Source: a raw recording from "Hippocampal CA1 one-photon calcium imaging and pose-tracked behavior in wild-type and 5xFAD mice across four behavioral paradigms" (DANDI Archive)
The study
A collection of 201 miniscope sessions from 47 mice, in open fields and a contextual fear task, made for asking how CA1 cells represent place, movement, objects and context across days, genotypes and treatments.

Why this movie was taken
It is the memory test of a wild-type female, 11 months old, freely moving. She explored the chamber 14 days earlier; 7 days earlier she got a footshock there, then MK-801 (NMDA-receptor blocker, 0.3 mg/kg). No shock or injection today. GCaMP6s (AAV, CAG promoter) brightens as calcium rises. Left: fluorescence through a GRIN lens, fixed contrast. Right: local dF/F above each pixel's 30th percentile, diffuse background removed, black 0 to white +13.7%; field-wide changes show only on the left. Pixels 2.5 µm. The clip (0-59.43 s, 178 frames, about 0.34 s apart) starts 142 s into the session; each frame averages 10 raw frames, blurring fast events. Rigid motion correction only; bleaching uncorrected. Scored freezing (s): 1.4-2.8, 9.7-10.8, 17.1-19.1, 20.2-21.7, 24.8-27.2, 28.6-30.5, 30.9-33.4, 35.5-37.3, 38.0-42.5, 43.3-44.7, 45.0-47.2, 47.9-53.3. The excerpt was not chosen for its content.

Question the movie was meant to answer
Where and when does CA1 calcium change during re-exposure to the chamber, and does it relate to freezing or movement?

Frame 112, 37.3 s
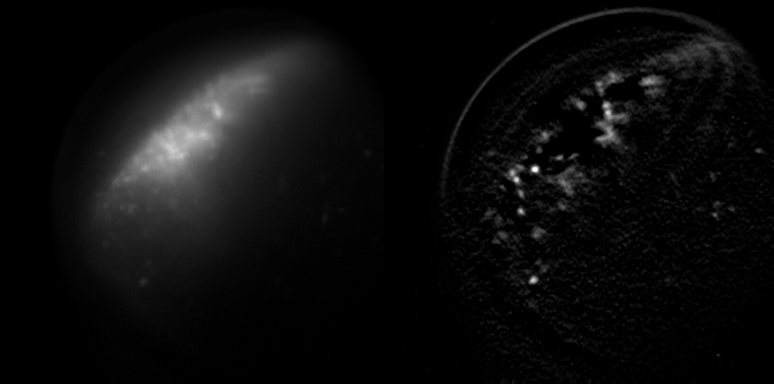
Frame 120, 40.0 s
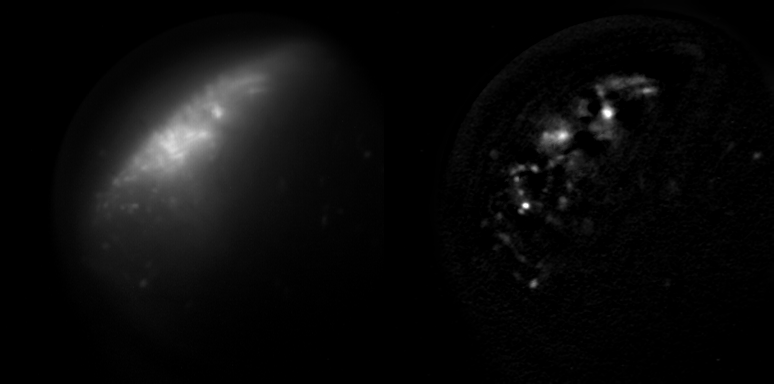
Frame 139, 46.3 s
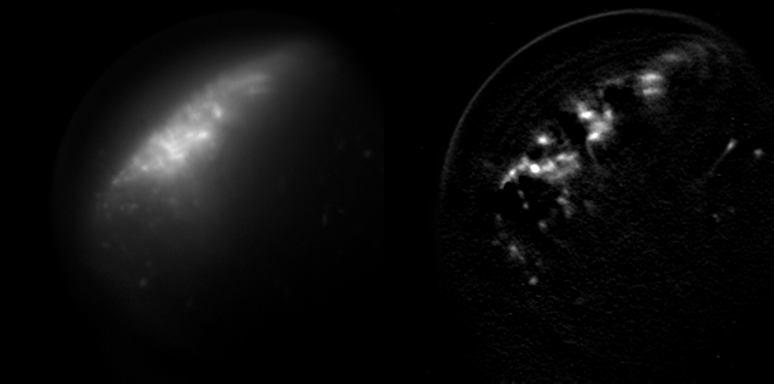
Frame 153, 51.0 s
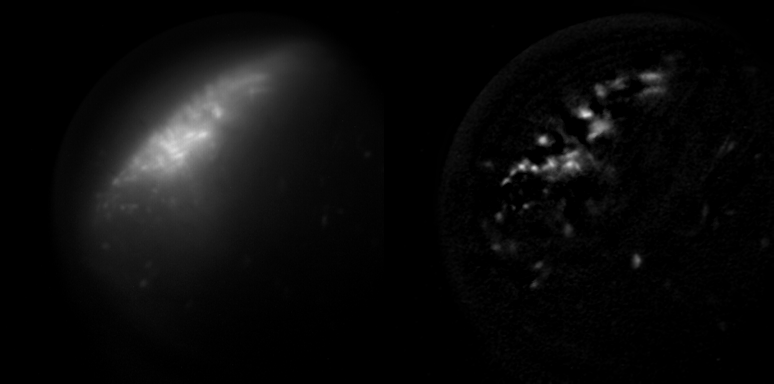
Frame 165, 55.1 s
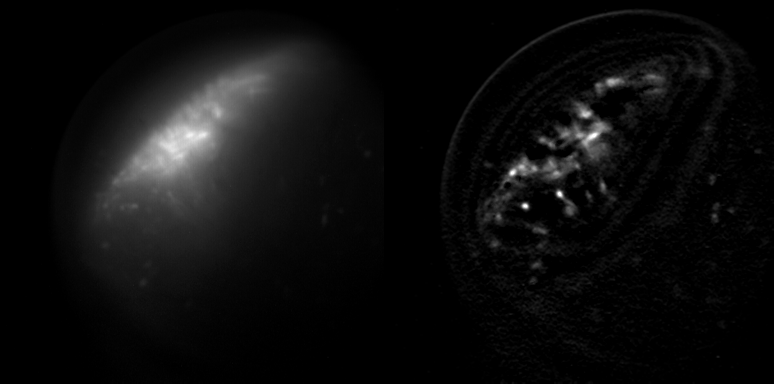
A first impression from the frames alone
A slowly lengthening active string grows outward from one strongly bursting soma during freezing. Frames: the soma and close neighbours are the only ceiling signal here at 42.3 s. By 44.0 s a thin tail extends toward the lower end. By 46.3 s a beaded curved string runs both ways from the soma and is roughly twice as long. It persists at 49.0 and 51.0 s, after the 46-47 s tissue displacement, while the soma's own raw signal declines. The notes treat the soma and chain separately, not as an ordered outward spread over about 4 s. Inference: this could be a sequential ensemble, slow local propagation (its pace looks closer to the reported calcium-microwave range than the final burst does, but must be measured), or one beaded process filling with calcium. Displacement near 46.3 s may exaggerate the last step.

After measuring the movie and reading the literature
A growing cell string, probably not a wave
In one minute of brain imaging from a mouse that often froze, spots beside one strongly flashing cell lit up over about eight seconds, but two of the eight lit too early for a single wave moving outward, so separate cells firing at their own times is the likelier, though unproven, account.

What speaks against my reading comes first. Of nine sites on the string, seven light in nearly outward order from the bursting soma (rho 0.85-0.95 with four filters), and 15 of 21 same-side pairs are ordered. The case against a wave rests on two sites, tail3 and r4, both on high-contrast edges. The full-rate, whole-session and demixed-cell tests that would settle it could not be run.

The first reader saw a string of small bright spots lengthen outward from one strongly bursting soma while the mouse froze. The brightening is real. The soma rises from 136 to 187 grey levels at about 42 s in unsubtracted fluorescence, and spots on both sides brighten later there too. Displacement of at most 0.45 px cannot make the main steps alone.

Slow continuous growth is not established. At display levels 60 and 100 the joined string keeps its length for over three seconds, then roughly doubles in one to two seconds. At 150 and 200 it never lengthens. Total lit length does climb earlier. On the lower side the far tip lights 2.7 s before the nearer spot. On the other, r4, 37 px away, lights over 2 s before sites at 18 and 30 px. In difference images these two look like local brightenings, and their timing is unchanged when field brightness and shift are regressed out. With all nine sites, rho is 0.41, p 0.27, but this test is weak. Leaving out tail3 and r4 was a choice made after seeing the data; the best pair-removal does as well in 10% of shifted-trace draws.

Earlier in the clip, seven of eight beads reached a third or more of their later peak, but a discrete onset was detected in only one. Two earlier, weaker soma bursts were not followed by outward order. In other movies, 0 of 5 showed it above chance; only 3 could be scored, one on a single burst, and slow waves would be missed.

The simplest account, inferred, is separate neighbours with their own events, joined by a display threshold, plus scattered light near the soma: about 74%. Loosely ordered recruitment stays possible at 14%, and a true microwave at 4%; its nominal 24 µm/s matches the published range (PMC11265795) but a line fits badly.

Processing could contribute: ten-frame averaging limits timing to 0.34 s, so one-frame differences mean little; thresholded local dF/F makes the joined line; a one-minute excerpt gives one event. Cause, cell identity and any link to freezing are untested. The record does not report it.

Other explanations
(a) Loosely ordered outward recruitment of separate neighbours after the burst, about 14%. For: seven of nine sites, rho 0.85-0.95. Against: the two excluded sites were chosen afterwards (10% by chance), and the soma's two earlier, weaker bursts were not followed by outward order: at 35.9 s tail2 and r3 rose at once, the nearest beads did not. Tail1 did rise slowly after the 29.5 s burst.
(b) Continuous slow propagation (microwave-like), about 4%. For: nominal fit 24 µm/s, within the published 5-25 µm/s. Against: the fit leaves 1.9 of 2.3 s scatter; tail3 and r4 precede nearer sites. Tail2 and r3 stepping in the same frame is not by itself evidence against a two-sided front.
(c) One beaded process filling, about 3%. Against: tail1 and tail2 r -0.49, soma and r2 r -0.70, though these include the soma's decay. A short process between tail2 and tail3 is possible by eye.
(d) Displacement or focus step as sole cause, about 2%. Against: sizes above. For a minor role: field brightness rises 17.0 to 19.1 at frames 138-141, and nuisance terms explain 12-79% of bead variance at 6.7-41 s.
(e) A recurrent co-active group, about 3%. For: soma, tail2 and r3 rise near 36 s, tail2 and r3 again at 46.0 s. Against: only two occasions, and the soma is absent from the second.

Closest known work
PMC11265795 (opened by passages) is the nearest: Ca2+ microwaves in CA1 after synapsin-AAV GCaMP/RCaMP, 200-300 µm diameter, 5-25 µm/s, plateau-like. Same: viral GCaMP6s in CA1, similar extent and nominal pace. Different: moving fronts there, two inverted sites of eight here; synapsin and two-photon there, CAG and one-photon here. Nothing is left that I can claim as new.
PMC12933062 (opened by passages): CA1 place cells show no local clustering in freely moving mice; earlier one- and two-photon studies reported some. Same: whether neighbours act together. Different: spatial tuning, not onsets over seconds.
PMC8815790 and PMC5823956 (not opened; abstract openings): neighbouring sources and background contaminate calcium traces. Same: possible cause of tail1 and r1 rising with the soma. Different: general methods.
PMC6608968 (not opened): CA1 ensemble activity in trace fear with freezing; nothing on spatial spread in the opening shown.

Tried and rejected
Rank test as proof of no order: rejected as underpowered. Injected waves at 15-40 µm/s score at or below 0.41 in 26-32% of runs, at 10 µm/s in 82%. Prior activity of most beads as proof of independence: weakened, since only 1 of 8 has a detected earlier onset. The detector also finds no onset anywhere in tail3, r2 or r4, so it misses gradual rises. Field-wide onset counts: 2 sites at frame 138, 1 at 139, so the jump is not a field-wide step. Tail3-r4 correlation 0.86 falls to 0.40 after nuisance terms, not claimed. The right-panel soma trace is at ceiling, so the left was used for timing. Onset fits for 9 hand-chosen sites, picked from this event's peak map, so the choice is not blind. First registration script failed, repeated; a check stopped partway, finished in a check.

Tests that could not be run: full-rate (10 raw frames unaveraged) onsets, the rest of the session, and demixed single-cell traces.

